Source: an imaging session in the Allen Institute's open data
# A motor cortex neuron that answers the cue after a reward, but rarely after a miss

A mouse could draw a water spout to its mouth by activating one chosen neuron in its motor cortex. The usual story of this experiment is that the neuron grows more active as the animal learns. This neuron did not. It gave a full-sized burst on the first trial, and its bursts were no larger a hundred trials later.

What varied was whether the burst came at all, and that depended on how the previous trial had ended. After a reward, the neuron burst at the start of two trials in three. After a miss, it did so on one in ten. Dozens of other cells rose and fell with it, and many had been its partners before the task began. The session shows a ready-made group of cells being called up at the right moment, giving way to others during drinking, and seldom answering the cue after failure. All measurements come from this one session in one mouse.

## The circuit and the task

The cells are excitatory neurons 150 micrometres deep in primary motor cortex, in upper layer 2/3. Neurons in this layer combine sensory and thalamic input, excite one another, and drive the deeper cells that carry commands out of the cortex. In this six-month-old male they made the calcium indicator jGCaMP8s, which brightens when a cell fires. A two-photon microscope followed 352 of them at 58 frames per second, through 3 minutes of rest, 17 minutes of task and 6 more minutes of rest. Just beforehand, cells in this field had been stimulated with light for 20 minutes.

Activity is given as percent brightening above a cell's baseline, and a quiet cell reads about 5 to 10%. A "burst" is a sharp calcium rise, since single spikes were not resolved. Cells sit in neuropil, a mesh of axons and dendrites that also glows. Cell counts include only responses that held under both a standard and a stricter removal of that glow.

Each trial began with the spout pulling back, followed 0.18 seconds later by a tone. The brightness of the chosen cell, the conditioned neuron, then set the speed at which the spout returned. If it arrived within ten seconds, a lick released water. The mouse earned 87 rewards in 108 trials. The experimenter changed the demand five times, so that full spout speed eventually required 5.8 times the original rise in brightness. The head-fixed mouse sat in a tube, so there was no running, and licks are the only movements available here.

## The opening burst depends on the last trial

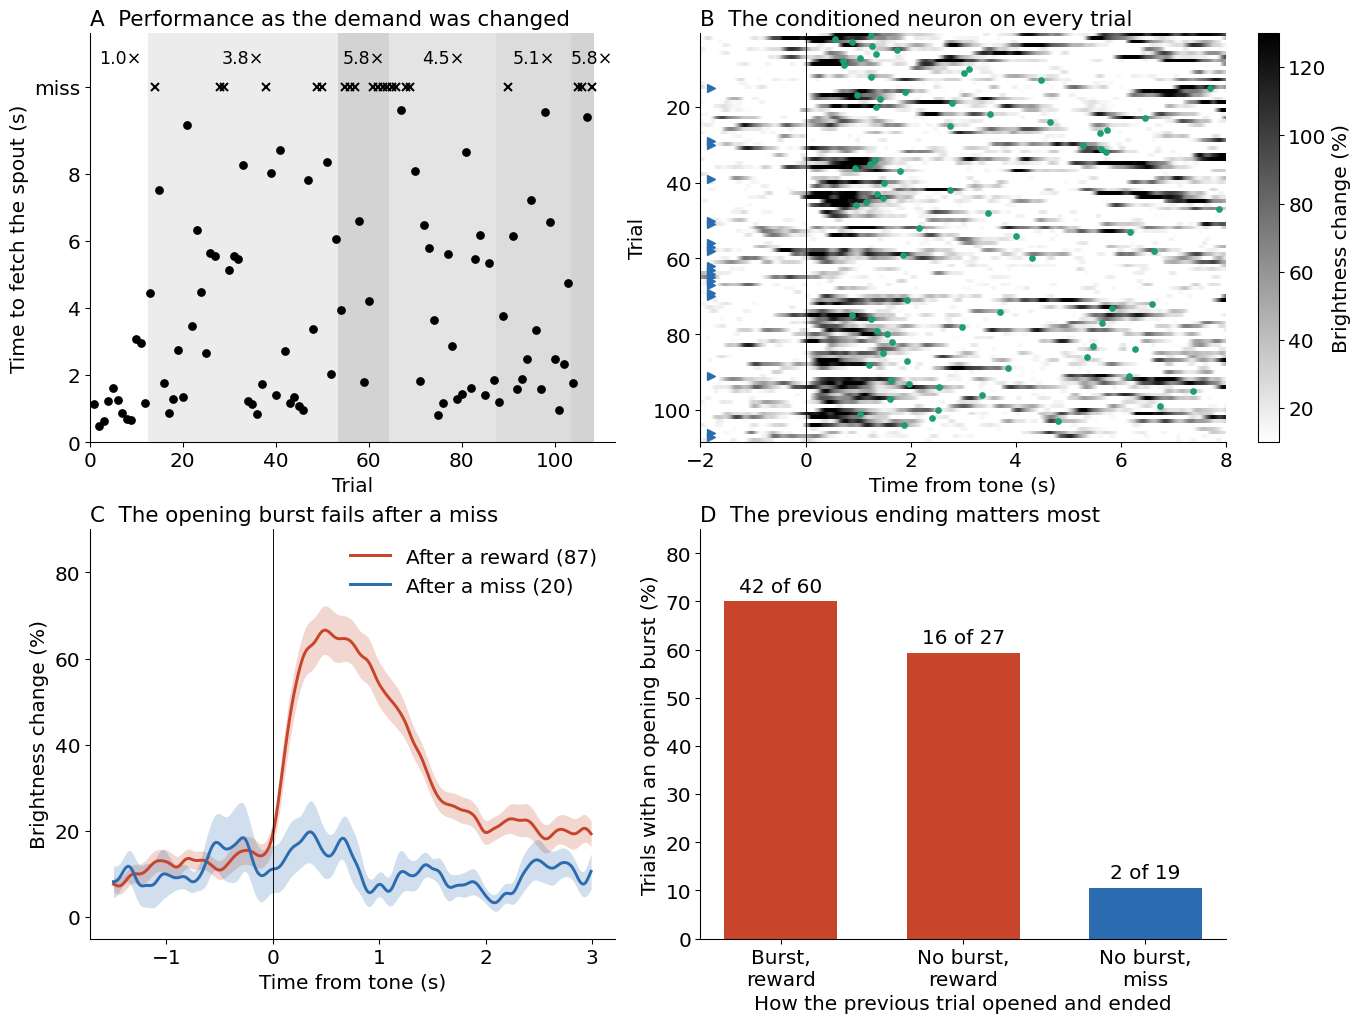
The quickest way to water was an opening burst, defined as mean brightening above 30% in the first 1.5 seconds after the tone. In panel B these form the dark column after time zero. Green dots mark rewards, and blue arrowheads mark trials that followed a miss. The burst reached half its height about 0.1 seconds after the tone and peaked at about half a second. Of 61 trials with such a burst, 60 were won, typically in 1.8 seconds. Of 47 without it, 27 were won, typically in 5.7 seconds.

The neuron gave an opening burst on 58 of 87 trials after a reward and on 2 of 20 after a miss. Its mean activity in that window was 52% against 13%, although it started from the same level in both cases (panel C). After rewards the spout arrived within two seconds 37 times. After misses it never arrived in less than five.

Good and bad spells alone could produce such a pattern, but they seem insufficient. Some trials opened without a burst and were rescued by later activity. The neuron then burst on 16 of the 27 following trials, nearly its usual rate. When an equally poor opening ended in a miss, it burst on only 2 of 19 (panel D; p = 0.002). The effect also held outside the session's two slumps, where just one of eight misses was followed by a burst.

Whether one miss invites another is less clear. The mouse won 89% of trials after a reward and 45% after a miss, but most of that gap reflects the slumps. Outside them, it won six of the eight trials that followed a miss.

Water need not cause the burst, since the first trial had one with no reward before it. After a reward the spout sits at the mouth, and its withdrawal is probably a strong signal to the whiskers. The next tone comes about 5 seconds after reward, and only once the neuron has gone quiet. After a miss the spout withdraws from farther away, and the tone comes just 1.5 seconds after the timeout. The neuron may therefore respond to seeing or feeling the spout leave, or need a pause between attempts. Spout travel alone seems insufficient, because none of the six misses estimated to have left the spout nearest the mouth was followed by a burst.

One possible mechanism is that the trial-start signal drives these cells only when the animal is ready to act, and that either a reward or a pause restores this readiness.

## The neuron supplied timing, with little sign of growth

In a study of this task across 78 sessions, conditioned neurons roughly doubled their activity by trial 40 (Daie and colleagues, 2026 preprint). Those neurons were chosen for responding weakly at trial start. The neuron here had one of the four largest trial-start responses of the 352 cells, so it may have had little to learn.

Its opening activity showed no trend across trials (rank correlation 0.08). Bursts averaged 75% in the first half of the session and 72% from trial 70 onward. Activity in the last second before reward did not grow either. The one hint of learning was reliability. After a reward, the neuron burst on 61% of trials up to trial 53 and on 82% of trials 70 to 104. That difference is borderline (p = 0.05), the periods were chosen after seeing the data, and rewards were larger in the second.

Timing mattered mainly for speed. Replayed through an estimate of the spout's rule with its timing shifted at random, the neuron's activity would still have earned about 77 rewards, against 86 with the true timing. But only about 12 would have come within two seconds, against 42 (38 in the real session).

The long slump began around trial 54, when the experimenter raised the demand to its maximum and enlarged the reward (panel A above, where the numbers give relative demand). The mouse won only 5 of trials 54 to 69. The harder rule does not directly explain those losses, because the same activity would have won just 6 under the earlier rule. The neuron's bursts slowed from 17 to 12 per minute, with the whole fall coming after trial 60. Five trials after the demand was eased, the neuron recovered to 21 bursts per minute, and the mouse won 34 of the next 35 trials. A return to the maximum demand was followed by three misses in four trials, and the session ended.

My guess is that the mouse briefly gave up after several slow or failed trials. The recovery argues against satiety or a fading indicator as the cause of the first slump.

## The neuron belongs to a group that was there beforehand

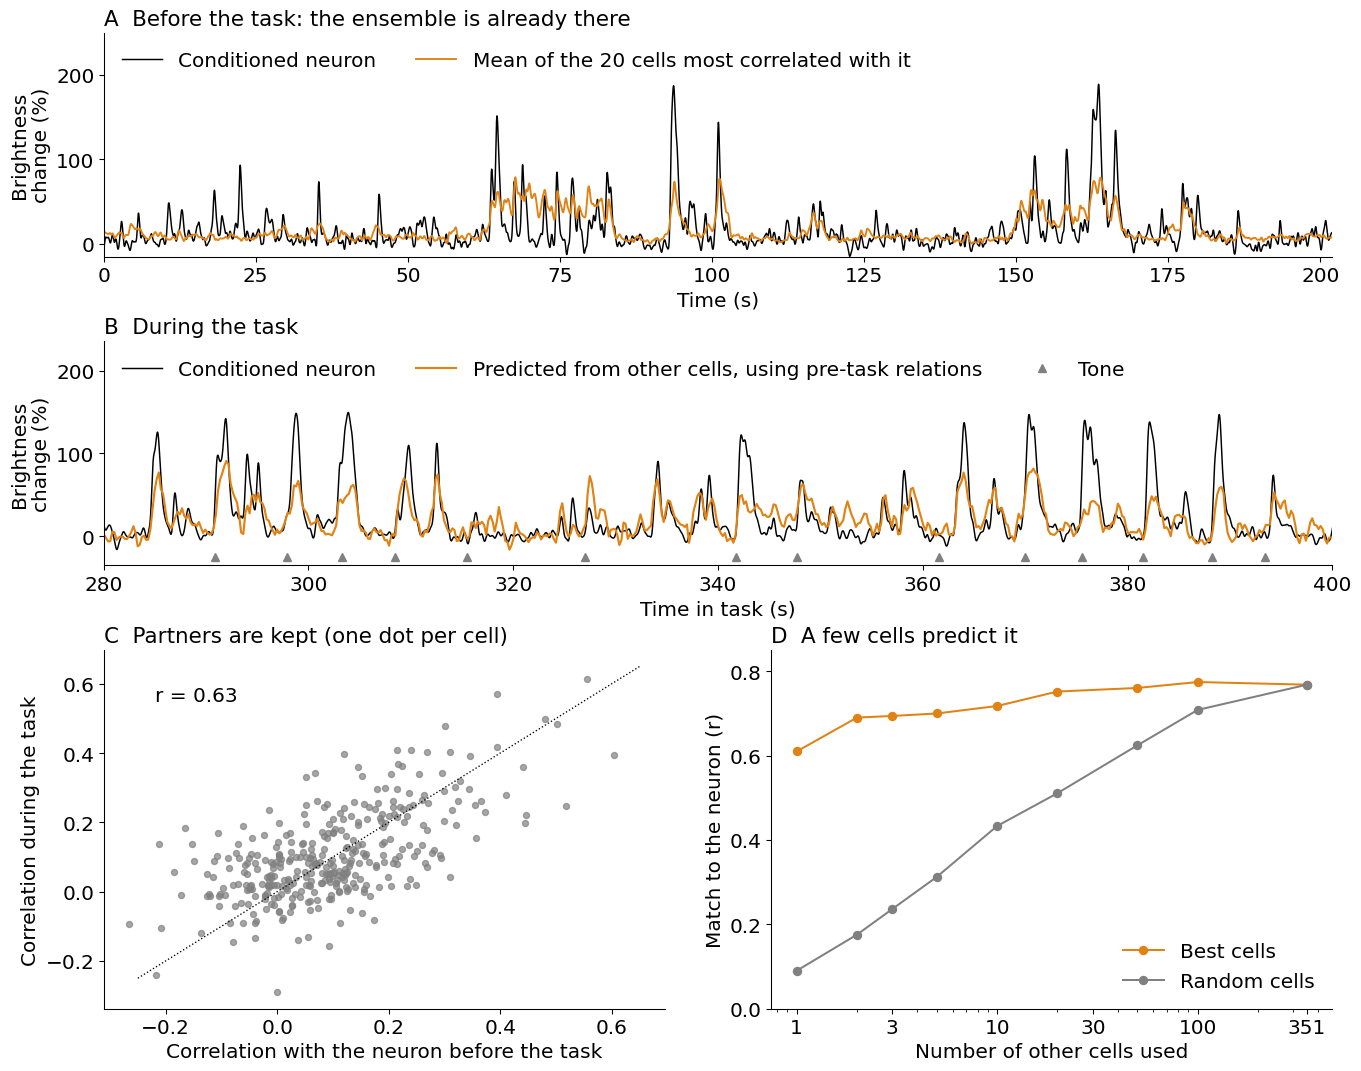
The conditioned neuron was one of 68 cells, 19% of the population, that became more active at trial start. This count depends heavily on the neuropil, since 165 qualified under the standard removal alone. Its close partnerships were fewer: 25 cells correlated with it above 0.3.

Much of this group, or ensemble, was already working together during the rest before the task. Its members switched on in brief events and in two episodes of about 20 seconds (panel A). Cells that accompanied the neuron at rest tended to accompany it in the task (panel C; r = 0.63 across cells). The 20 best partners at rest also shared its dependence on the last trial. At trial start they brightened by 23 percentage points after a reward and not at all after a miss.

Relations measured in those three minutes of rest were enough to predict the neuron's task activity from the other cells (panel B). The match was r = 0.69, or 0.64 with stricter neuropil removal, against less than 0.07 with shifted timing. Relations measured within the task, and tested on separate stretches of it, did only somewhat better. They reached 0.77, which accounts for 60% of the neuron's variance. The two best cells alone gave 0.69, while 50 random cells gave 0.62 (panel D).

Much of this shared activity spanned the whole field. The neuropil everywhere brightened at trial start, by about 10 points after a reward and only briefly after a miss. Its average glow tracked the neuron at r = 0.54 and the 20 partners at 0.82. With that common signal removed, the prediction from rest fell to 0.46, and only about three cells still correlated with the neuron above 0.3. The ensemble is thus a small specific core within a widespread surge.

The partners were not merely reacting to a spout that the neuron had set moving. They tracked it about as closely while the spout was parked between trials (r = 0.64) as over the whole task (0.60). Nor were they duplicate images of one cell, since their frame-to-frame noise was essentially independent. The neuron led its partners by about 70 milliseconds, although a faster calcium signal could give the same lead.

In monkeys, motor cortex largely keeps its existing patterns of co-activity during fast interface learning (Sadtler and colleagues, 2014; Golub and colleagues, 2018). This session fits that picture, with shared input or mutual excitation probably binding the group. My guess is that the ensemble accompanies a body movement, perhaps of the forelimb, which the mouse makes spontaneously at rest and on cue in the task. Arousal could also contribute.

## The neuron falls silent during drinking

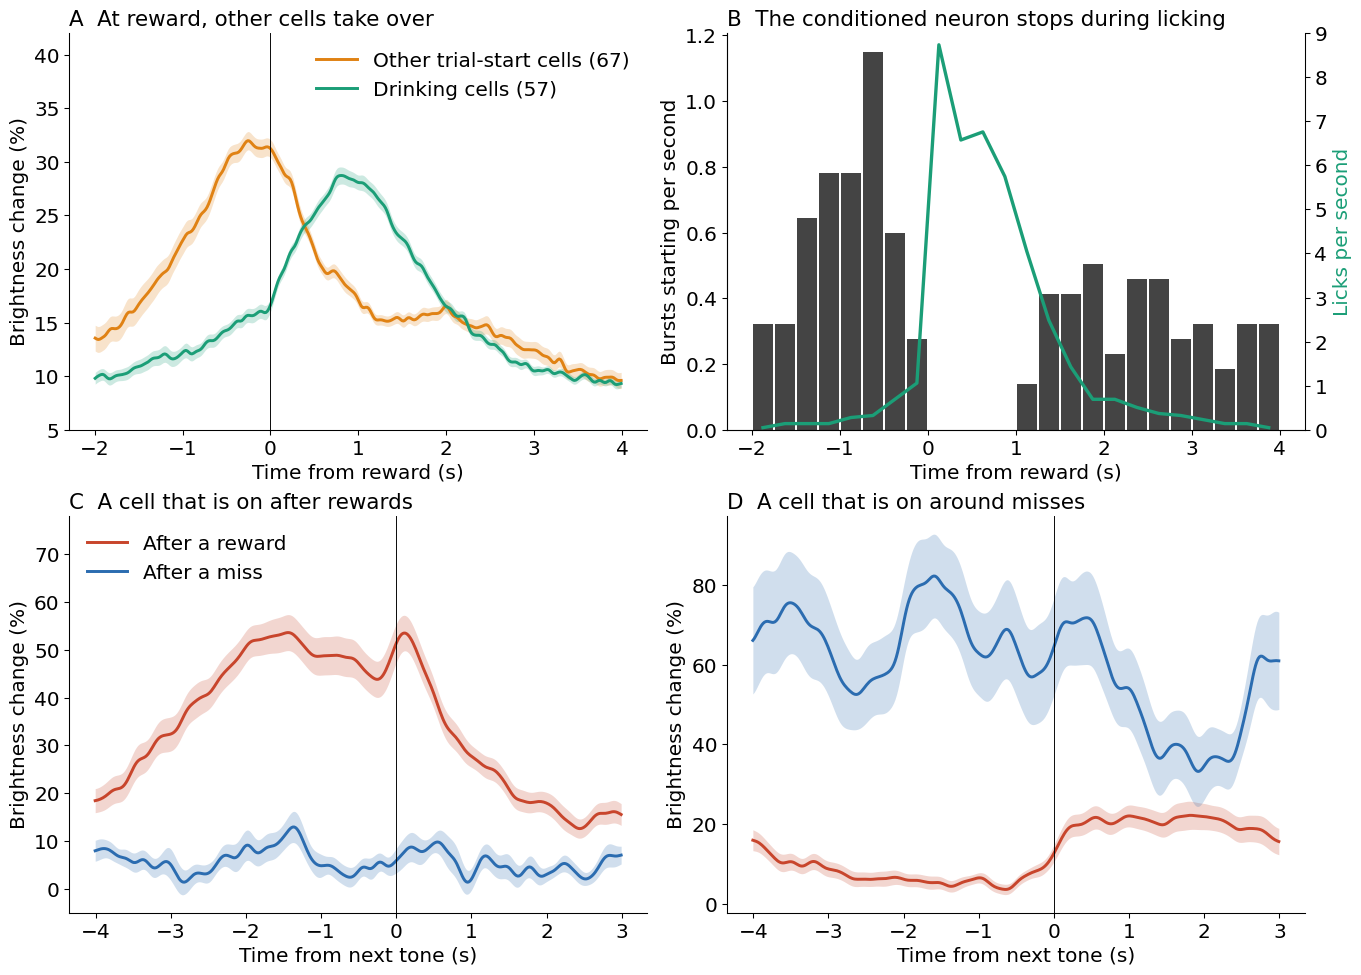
The mouse was ready for the spout. Its first rewarded lick came a median of 0.08 seconds after arrival and began a bout of about nine licks lasting 1.2 seconds. During that bout, activity passed to different cells (panel A). Compared with the second before reward, 57 cells brightened and 100 dimmed, on average back to their level between trials. The trial-start cells as a group faded only partway. Most of the 57 drinking cells were not trial-start cells, and most peaked between 0.5 and 1.4 seconds after the reward, spanning the middle and end of the bout.

The conditioned neuron stopped bursting almost completely (panel B). Between 0.2 and 1.2 seconds after reward, it began one burst across all 87 rewards. Some decline is inevitable, because rewards follow bursts and bursts end. But when a burst was not followed by licking, the neuron burst again in the equivalent window 29% of the time (43 of 149). Ordinary recovery from a burst therefore does not explain the silence.

As licking ended, the neuron resumed, with 35 bursts between 1.5 and 2.5 seconds after reward. These earned nothing. Because the task waited for the neuron to go quiet, its late activity delayed the next trial by more than half a second after 45 of the 87 rewards. Its firing was evidently tied to something broader than moving the spout.

Licking was easy to read from the population. On a scale where 0.5 is chance and 1 is perfect separation, the best single cell distinguished licking from other times at 0.91 in held-out data. Twenty random cells reached 0.82, and all cells together 0.95. Unrewarded bouts were mostly one or two licks, too brief to show whether the drinking cells follow the tongue, the water or swallowing.

Fetching and drinking thus look like successive states of the same patch of cortex. The drinking cells may suppress the conditioned neuron through local inhibitory neurons, which were not imaged. Alternatively, the input that drives it may simply stop once the spout has arrived.

## Before a trial, cells reflect how the last one ended

In the second before the spout withdrew, the population distinguished a previous reward from a previous miss almost perfectly, scoring 0.97 on held-out trials. About eight cells separated the two cases well on their own, where shifted trial orders yielded at most one. The best cell matched the whole population, whereas 20 random cells reached only 0.77. Weaker signals were spread more widely, since the population still scored 0.93 without its ten best cells.

Two cells show the contrast. One switched on about two seconds after reward, once licking was over, and stayed on until the next trial began (panel C above). Before the tone it averaged 48% after a reward and 4% after a miss. The other did the reverse, at 6% and 64% (panel D). This second cell was already active while the trial was failing, so it is unlikely to be announcing an error. It may mark waiting without reward.

Mouse motor cortex is known to carry the outcome of one attempt into the next (Levy and colleagues, 2020), and it is tempting to think that these cells arm the opening burst. The evidence here does not support that. Among trials that followed a reward, neither cell's level predicted the size of the coming burst. The other cells taken together did no better (held-out r = −0.13, within chance), and the conditioned neuron's own prior level gave only a weak hint (r = 0.21).

A third of post-reward trials lacked the burst, and nothing measured in this layer clearly foretold which ones. The deciding input may arrive from premotor cortex or thalamus as the trial starts. The outcome cells could equally reflect posture, the nearness of the spout or the time since the last attempt, with no memory of the outcome involved.

## Five nearly silent cells switched on at the end

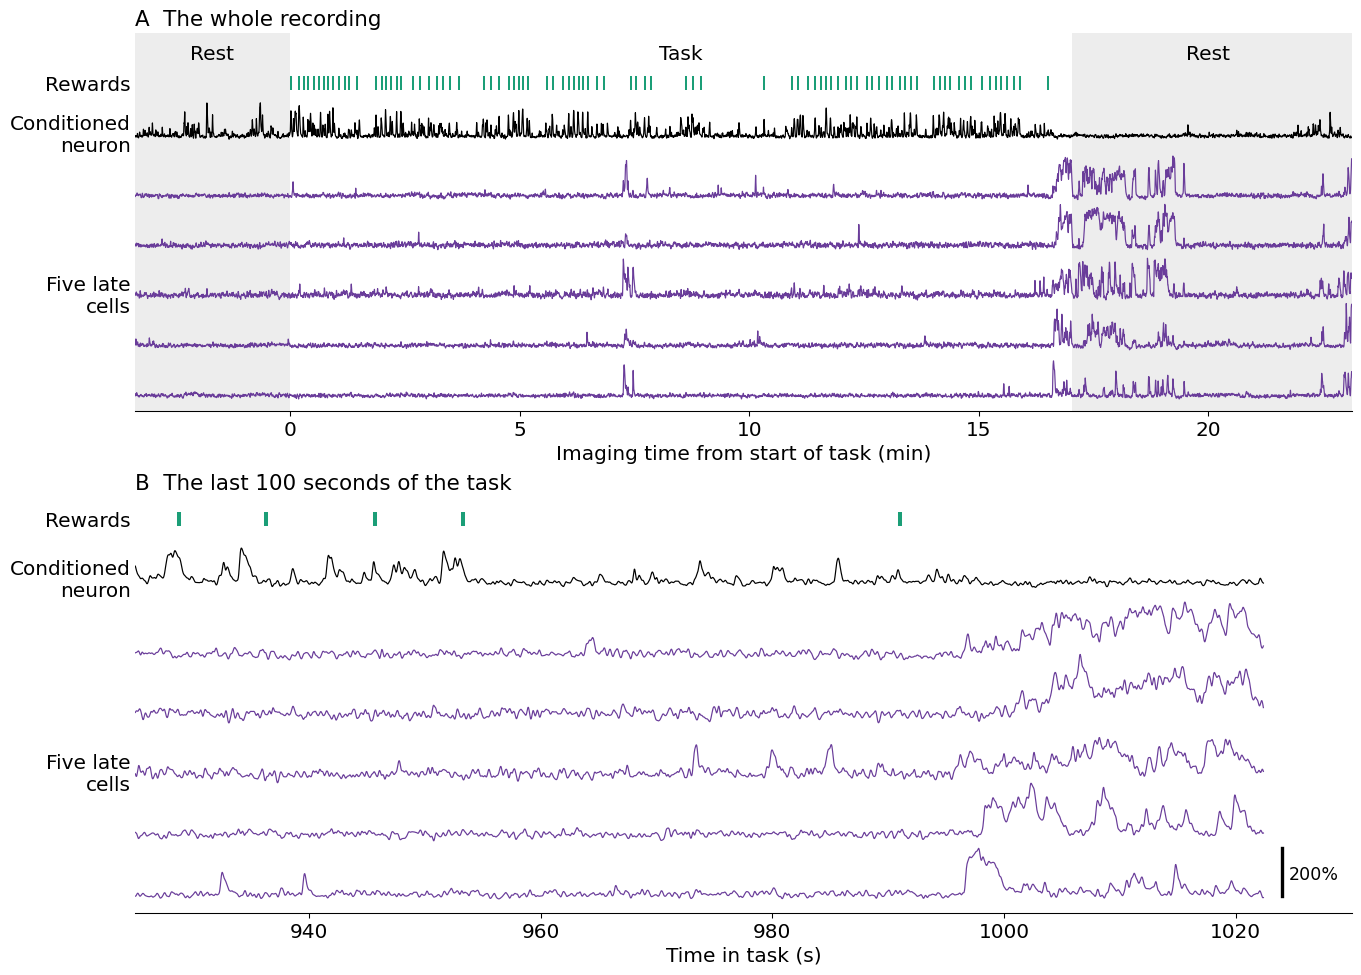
Five cells did almost nothing for most of the recording. As a group they were never active during the first rest. In the first 16.6 minutes of the task they were active for just seven seconds, all within one episode near trial 50.

Six seconds after the final reward they switched on, one after another over a few seconds. They stayed on for 91% of the remaining 26 seconds of task recording and for 26% of the rest that followed, in episodes that could last over 20 seconds. Their peaks of 190 to 270% matched or exceeded the conditioned neuron's largest bursts. During the 124 seconds in which this group was active, the conditioned neuron did not burst once. But it also stayed nearly silent for over two minutes after their main run ended, so the two need not exclude each other. Its overall rate in the final rest was 4 bursts per minute, down from 12 before the task.

A shift of focus is an unlikely explanation. Each cell had its own onset and fluctuations, and the neuropil around each changed by about 5% or less. The group was probably not created by the task, because two of its members shared similar episodes during the earlier light stimulation. It is also no general signal of failure, since it stayed off throughout the long mid-session slump.

My guess is that these cells report a sustained posture or contact, such as a repositioned paw. They were noticed after the fact and rest on few episodes. Still, they show that cells which look silent for twenty minutes can be among the most strongly driven in the field once the right state occurs.

## What the session suggests

The interface read one neuron, but that neuron moved with an existing ensemble and with a surge across the whole field. The ensemble fired at trial start, gave way to drinking cells at reward, and usually answered the next cue only after a reward and the accompanying pause. Performance rose and fell with how often it was recruited, while the size of the neuron's bursts stayed about the same.

This does not exclude synaptic change, and Daie and colleagues found that local connections do change with learning in this task. Earlier training may also have taught the mouse to call up these cells on cue. Three simple experiments would test the central idea: following some misses with free water, some with a dry spout at the mouth, and some with a longer pause. Whichever restored the opening burst would show whether this circuit is readied by reward, by the departure of the spout or by rest.

